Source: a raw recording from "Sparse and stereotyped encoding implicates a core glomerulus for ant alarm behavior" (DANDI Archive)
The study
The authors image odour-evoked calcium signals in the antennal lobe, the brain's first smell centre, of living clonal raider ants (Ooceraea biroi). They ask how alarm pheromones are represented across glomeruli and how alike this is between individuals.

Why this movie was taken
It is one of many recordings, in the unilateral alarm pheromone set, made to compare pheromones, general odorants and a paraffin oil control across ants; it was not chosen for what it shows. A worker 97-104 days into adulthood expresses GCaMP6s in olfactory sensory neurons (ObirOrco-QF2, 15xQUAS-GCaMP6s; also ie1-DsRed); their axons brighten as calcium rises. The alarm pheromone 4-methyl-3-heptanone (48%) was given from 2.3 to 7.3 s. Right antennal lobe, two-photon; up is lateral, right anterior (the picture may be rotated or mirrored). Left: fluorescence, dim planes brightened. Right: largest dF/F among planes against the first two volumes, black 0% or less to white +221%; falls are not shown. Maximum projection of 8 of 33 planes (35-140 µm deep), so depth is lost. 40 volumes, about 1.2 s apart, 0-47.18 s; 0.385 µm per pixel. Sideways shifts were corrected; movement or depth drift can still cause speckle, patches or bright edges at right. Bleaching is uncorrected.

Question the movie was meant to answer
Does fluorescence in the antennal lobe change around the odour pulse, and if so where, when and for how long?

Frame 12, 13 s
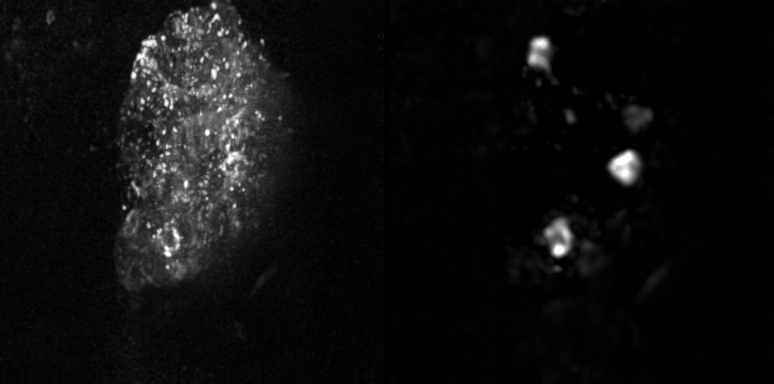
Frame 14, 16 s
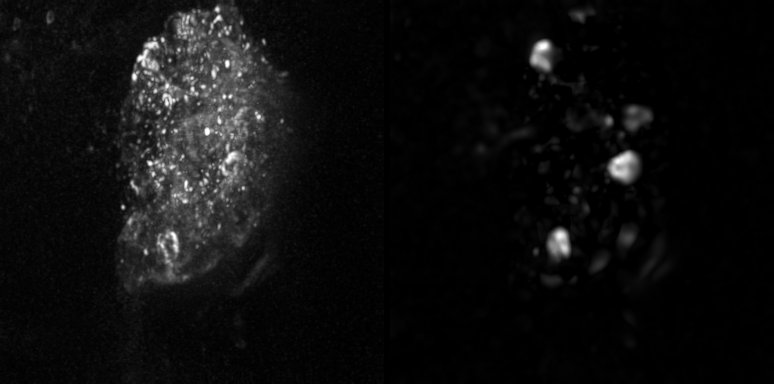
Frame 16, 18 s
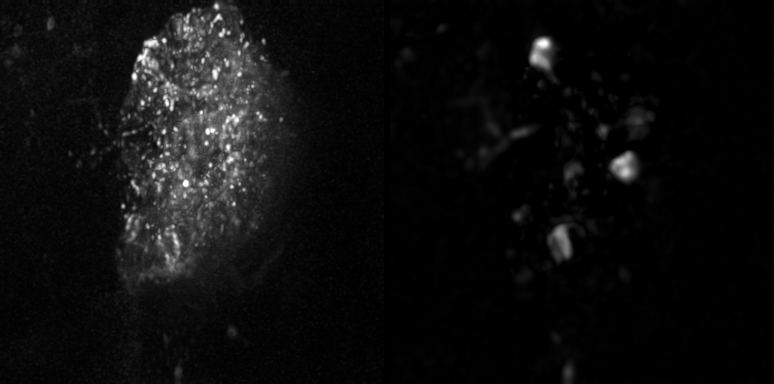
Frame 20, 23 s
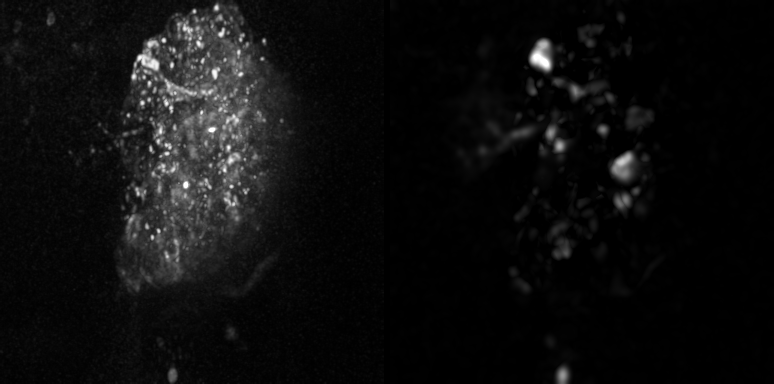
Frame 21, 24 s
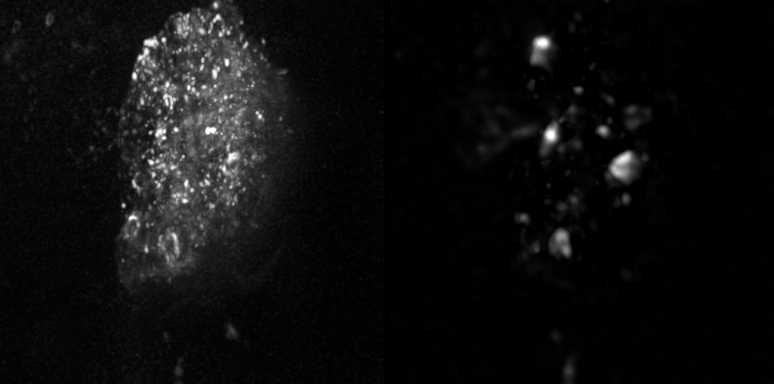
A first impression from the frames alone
Input to glomeruli driven by the same ketone pulse lasts for very different times, and one does not end within the recording. In the frames, both glomeruli are strong from 8 to 17 s. The anterior one is weak and fragmented by 36-38 s. The lateral core of the posterolateral one is still compact and bright in every volume at 47 s, almost 40 s after odour-off. GCaMP6s decay takes at most seconds, so it cannot hold a signal this long. Odour lingering at the antenna could prolong both, but equal lingering does not by itself explain a difference. Inference: receptor affinity or shut-off, or presynaptic inhibition, differs between the two inputs. A persistent channel could keep an alarm state going or encode time since exposure. Drift makes the exact decay times uncertain.

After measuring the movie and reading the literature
One alarm-odour input outlasts its neighbour in one ant
In all three trials checked from one ant, part of one spot in the brain's smell centre was still lit about 40 seconds after a 5-second puff of alarm odour while another spot had largely or wholly faded; the cause is untested, but the first spot may simply be sensitive enough to keep detecting leftover odour.

Three limits come first. The cause is untested, because odour at the antenna was not measured. No paraffin oil trial was available. Everything about the posterolateral glomerulus (PL) comes from one ant: two other ants given 48% showed no such response in the eight planes sampled.

Within that ant the contrast is real. In 3 of 3 trials PL's lateral core outlasts the anterior glomerulus (ANT). At 42-47 s the core keeps 0.83, 0.96 and 0.62 of its 8-16 s level (48%, 48% repeat, 3%), and ANT keeps 0.30, 0.20 and 0.01.

Could the picture have made this? The right panel takes the largest rise among planes and hides falls, and the lobe drifts, so late patches can be false: spots with no tie to the odour grow as bright as the core. PL's two parts also flicker in opposition. I therefore compared early and late volumes whose surrounding tissue matched best. The core still keeps 0.84, 0.93 and 0.63, and ANT 0.32, 0.28 and 0.02; raw fluorescence normalised to the lobe agrees. ANT's match was poor in the repeat, so part of its loss there may be drift. Eight planes and a projection cannot replace registration in all 33.

The claim must be narrow. PL as a whole keeps 0.54, 1.11 and 0.37; its medial part fades in two trials but not, on dF/F, in the repeat. A third glomerulus also keeps much of its signal at 48%, though not at 3%. Clipping flattens the core, most at 3%.

The dose comparison suggests a cause. The core is about as large at 3% as at 48%, while ANT is smaller; the core leads ANT at 20% of peak in 3 of 3 trials; and ANT's half-fall moves from 16.9 to 35.1 s. Shifting the 3% core curve by that delay predicts the 48% curves better than no shift (errors 0.07 and 0.06 against 0.18 and 0.28). This fits slowly clearing odour read by inputs of unequal sensitivity. A dose-dependent slow shut-off is not excluded.

The source paper could not be opened. The companion PMC11265976 describes time courses for named alarm glomeruli and notes slower decline of 3-hexanone responses in PGb of older ants. In flies, responses outlasting strong pulses are known and lingering odour is left open. What is left as new is the contrast within one ant and its dependence on dose. Deciding tests: odour clearance by photoionisation, finer doses, paraffin oil, more ants.

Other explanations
1. Slow shut-off in PL (slow unbinding, persistent transduction or firing, weak presynaptic inhibition). For: core almost flat at 48%. Against: a dose-independent version fits worse. A dose-dependent version is not excluded. About 22%.

2. Depth drift or the display as the whole cause. For: opposed flicker, odour-free spots, poorer match for ANT in the repeat. Against: matched volumes keep the contrast in 3 of 3 trials, though drift is not fully controlled for ANT in the repeat; core onset is odour-timed; in 3%, the steadiest movie, the core is the only late patch. About 8% as the whole cause; likely to change the size.

3. Saturation or slow GCaMP6s. Can flatten a plateau; decay of seconds at most (established knowledge) cannot hold 40 s. Under 5%.

4. Two structures in the PL blob, with only one persistent (adjacent glomeruli or parts at different depths). Compatible with all the above and not resolved in a projection; it would change the name of the unit, not the contrast.

5. Bleaching lowers, never raises, signals; lobe-normalised traces keep the contrast.

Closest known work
Nearest opened: PMC11265976. Same species, sensor, odour delivery and 5 s pulse; time series per glomerulus; reports 3-hexanone responses in PGb declining more slowly in old than young ants. Left as new, against what could be read: within one ant, PL's core outlasts ANT for 4-methyl-3-heptanone (3 of 3 trials), and ANT's duration grows with dose (3 trials).

PMC4994068 (opened): fly receptor neurons keep firing for seconds after strong pulses, more at higher dose; leaves open lingering odour or intracellular cascades; presynaptic GABA receptors sharpen terminals. Differs in species and time scale; here terminals stay bright.

PMC3499765 (opened): temporal response dynamics of fly olfactory neurons depend on receptor type; pulses of 2 s or less.

PMC13733831 (opened, no match for the terms searched). PMC4689513 (abstract only): persistent firing after brief stimuli.

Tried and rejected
Whole-blob decay as the measure: mixed (0.54, 1.11, 0.37) and confounded by jitter. Exponential tau for the 48% core: too flat to fit. Late brightness alone: odour-free spots match or exceed it. Claim that PL is the only lasting input: rejected, the row-239 glomerulus also keeps much at 48%. Claim that PL's medial part always fades: holds in 2 of 3 trials on dF/F. PL in other ants: none found; a spot in rec_15996390 (row 118, column 153) jumps on at frame 11, several volumes after the other responses, and falls to 0.04; not counted as PL.

